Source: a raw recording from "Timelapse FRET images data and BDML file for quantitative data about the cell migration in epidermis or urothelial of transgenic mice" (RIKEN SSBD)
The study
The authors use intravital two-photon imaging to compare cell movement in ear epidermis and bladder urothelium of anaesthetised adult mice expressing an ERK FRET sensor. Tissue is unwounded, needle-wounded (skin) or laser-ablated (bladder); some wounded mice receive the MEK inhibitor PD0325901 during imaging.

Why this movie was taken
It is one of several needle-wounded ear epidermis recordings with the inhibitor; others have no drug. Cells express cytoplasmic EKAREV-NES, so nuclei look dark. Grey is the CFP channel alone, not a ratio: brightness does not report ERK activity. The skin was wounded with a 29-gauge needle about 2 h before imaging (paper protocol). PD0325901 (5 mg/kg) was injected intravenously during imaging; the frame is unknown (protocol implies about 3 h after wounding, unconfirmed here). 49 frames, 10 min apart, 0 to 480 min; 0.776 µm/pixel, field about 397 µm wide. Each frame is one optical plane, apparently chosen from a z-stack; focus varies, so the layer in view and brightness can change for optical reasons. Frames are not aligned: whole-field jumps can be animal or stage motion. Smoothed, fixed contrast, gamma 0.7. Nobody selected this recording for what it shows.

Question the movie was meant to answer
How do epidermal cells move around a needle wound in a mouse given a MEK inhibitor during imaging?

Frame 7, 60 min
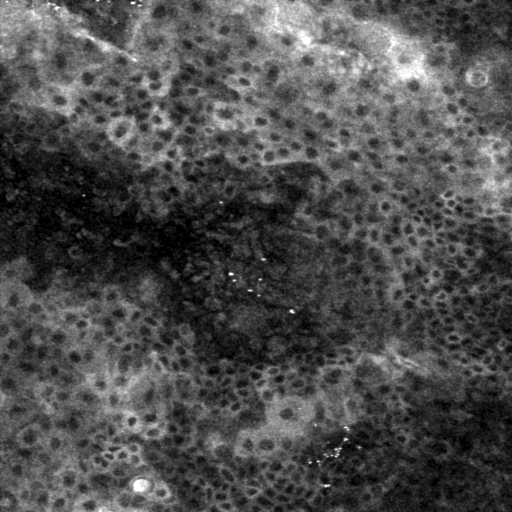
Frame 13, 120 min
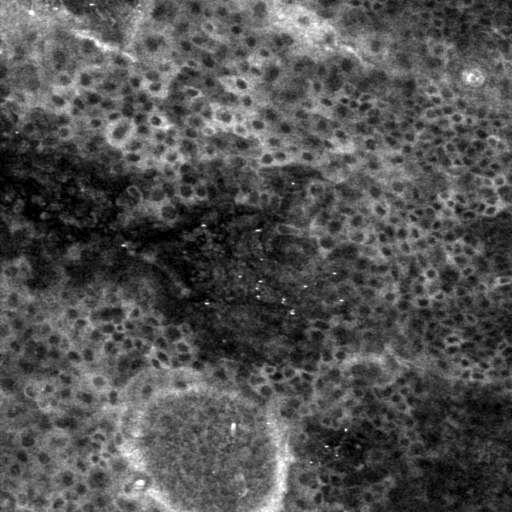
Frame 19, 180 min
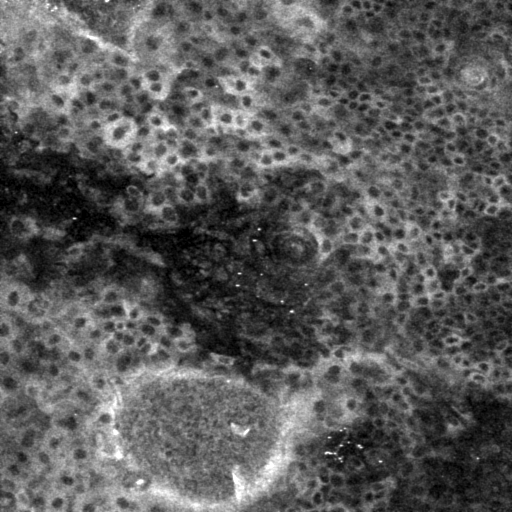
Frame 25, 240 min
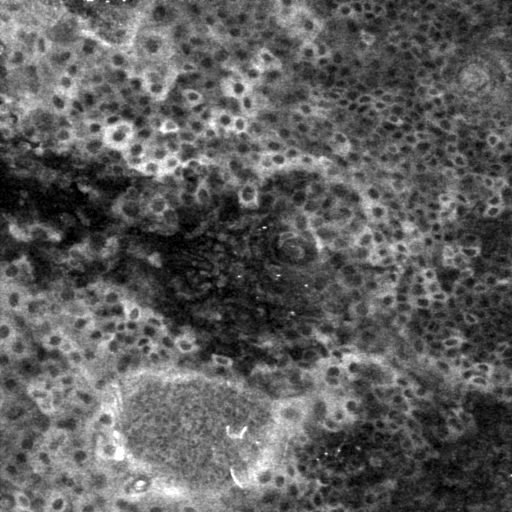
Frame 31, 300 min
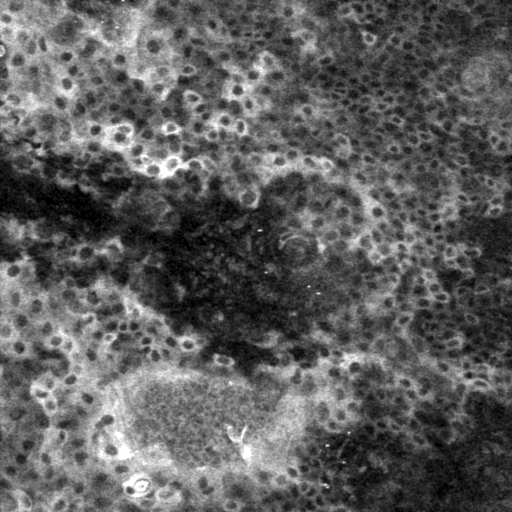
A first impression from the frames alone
The cells stop advancing when the neighbouring disc stops widening. The frames show the disc appearing by 80 min, widening until about 150 min, then holding and slowly shrinking. The earlier tracking notes put the inward advance of the margin cells in almost the same window, with a sharp drop at about 150 min. The notes treat the two separately. One tissue deformation (swelling, pressure or settling of the mount) may have carried cells inward and then stopped, so the apparent drug-like stall could be partly mechanical. Against this, the right margin moved leftward, which a simple push from the disc would not produce. The coincidence is observed and the coupling is inferred.

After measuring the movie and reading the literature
A spreading dimple may push one wound edge
In one drug-treated mouse ear, most tracked skin cells east of a newly appeared round area moved outward while it widened, and it may have pushed the neighbouring wound edge, but the far wound edges closed toward it, so it alone cannot explain why closure slowed.

Whether skin settling or the drug slowed this wound cannot be settled: there is no z-stack, injection time or ERK ratio. No other movie (0 of 3) offers a second disc.

What is seen is narrower than the first report. A round nucleus-free area appears by 80 min and stops widening near 140 min. The wound edges slow at about 90-160 min, with wide intervals. But three of four edge sectors began advancing 30-50 min before the ring, and three kept 17-31% of their speed.

Tissue near the disc was displaced on at least one side. East of it, 20-27 of 31 tracked cells moved outward during widening, and 10 of 33 afterwards, whichever of four drift references was used; 17-21 of 31 moved away from the wound as well. West of it the result is weak (11-19 of 23). North of it all or nearly all moved outward, but wound closure predicts the same, and that box includes wound bed and rim.

The far edges behave differently. At 90-150 min, 25-29 of 34 top cells and 42-46 of 50 right cells moved toward the wound, most of them also toward the disc. A push from the disc would do the opposite. Their speed does not follow disc growth (r = 0.11 and -0.16), whereas bottom, lower-left and east tissue does (0.57-0.71; 16 intervals, so only supportive). The lower-left edge may therefore share in the local effect.

Several measurements go against a clean radial push. West flow anticorrelates with growth (-0.55). An arbitrary centre nearby gives a stronger mean divergence. The bottom edge moved from 50 min, before the ring; either an unseen height change had begun, or closure had.

Could imaging produce it? Partly. One plane was chosen per frame from a stack, so the disc outline and its later shrinkage can be optical: cells outside did not flow back. Nuclear size, a crude layer proxy, changed mainly in the first hour and was roughly steady later. Layer change alone therefore does not easily explain the cell tracks at 90-150 min. Smoothing would not create opposed motions.

In the other three movies inward speed rose over the window in which it fell here. This makes the fall specific to this recording and argues against a common time-locked drug stall, although injection times may differ. The nearest opened paper, PMC6387119, reports inhibitor-blocked epidermal migration and no such disc. The source paper was not readable.

Practical conclusion: treat the bottom margin of this recording cautiously in drug analyses. Drug effect, shared settling and natural decline all remain open for the far edges.

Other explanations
1. MEK-inhibitor slowing plus chance coincidence: about 40% as main reason the far edges slowed. For: a review states the inhibitor blocked epidermal migration. Against: injection frame unknown; 2 of 2 other inhibitor movies speed up over the same window.

2. One mount, swelling or pressure change driving both convergence and disc: about 30%. For: shared end time; frame-to-frame correlation rising from about 0.76-0.86 to 0.91 by frame 16; a bright superficial patch in the upper right at 40-100 min; ear held between cover glass and silicone in the related protocol. Against: nuclear diameter changed mostly before 60 min at the top (6.1 to 7.8 µm) while convergence went on to about 140. The decisive height test cannot be run.

3. Layer change read as movement: about 15% as main cause, likely a contributor before 60 min. Against: right-side diameter 6.4-6.8 and top 7.2-7.8 µm over 60-150 min.

4. Natural end of an early closure burst: about 15%. Against: the undrugged control speeds up instead, though it is one mouse and one wound.

5. Disc area as optical section only: fits the shrinkage, when surrounding tissue shows no return flow (0.05 µm/h); does not fit eastern cells during growth.

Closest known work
Nearest: PMC6387119 (opened), a review of the source experiment. Same: wounded epidermis slowed by MEK inhibitor. Different: no disc or mechanical contribution.
PMC4337632 (passages opened): same sandwich-type ear mount; no such deformation in passages read.
PMC7723264 (passages opened): intravital scratch wounds, about 0.05 µm/min (3 µm/h) near the edge; similar speed, no drug, no dimple.
PMC7187339 (passages opened): motion artefacts and cover-slip pressure; the general class, no wound-margin case in passages read.
What is left is a possible mechanical contribution to one margin of this one recording, a caution and not a new biological result.

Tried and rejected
Texture segmentation failed; rim trace used instead. Joint wound-plus-disc regression: terms correlated (r=0.78), with 'disc' values before the disc existed; not used. Single source stopping the whole margin: wrong direction at top and right, earlier onset, no correlation with growth. Null centres: disc not a unique maximum. Four drift references: east, top and right results hold at 90-150 min; west and the 50-80 min disc flow do not. Upper-right drift reference is unreliable at 50-80 min (it inflates right-side speed to 7.07; others give 4.5-5.5). Push-versus-pull gradient: direction fits push, confounded by rim and wound bed. Within 80-150 min alone (7 intervals) growth correlations are top -0.24, right -0.39, lower-left 0.55, bottom 0.43, west -0.74, east 0.86.

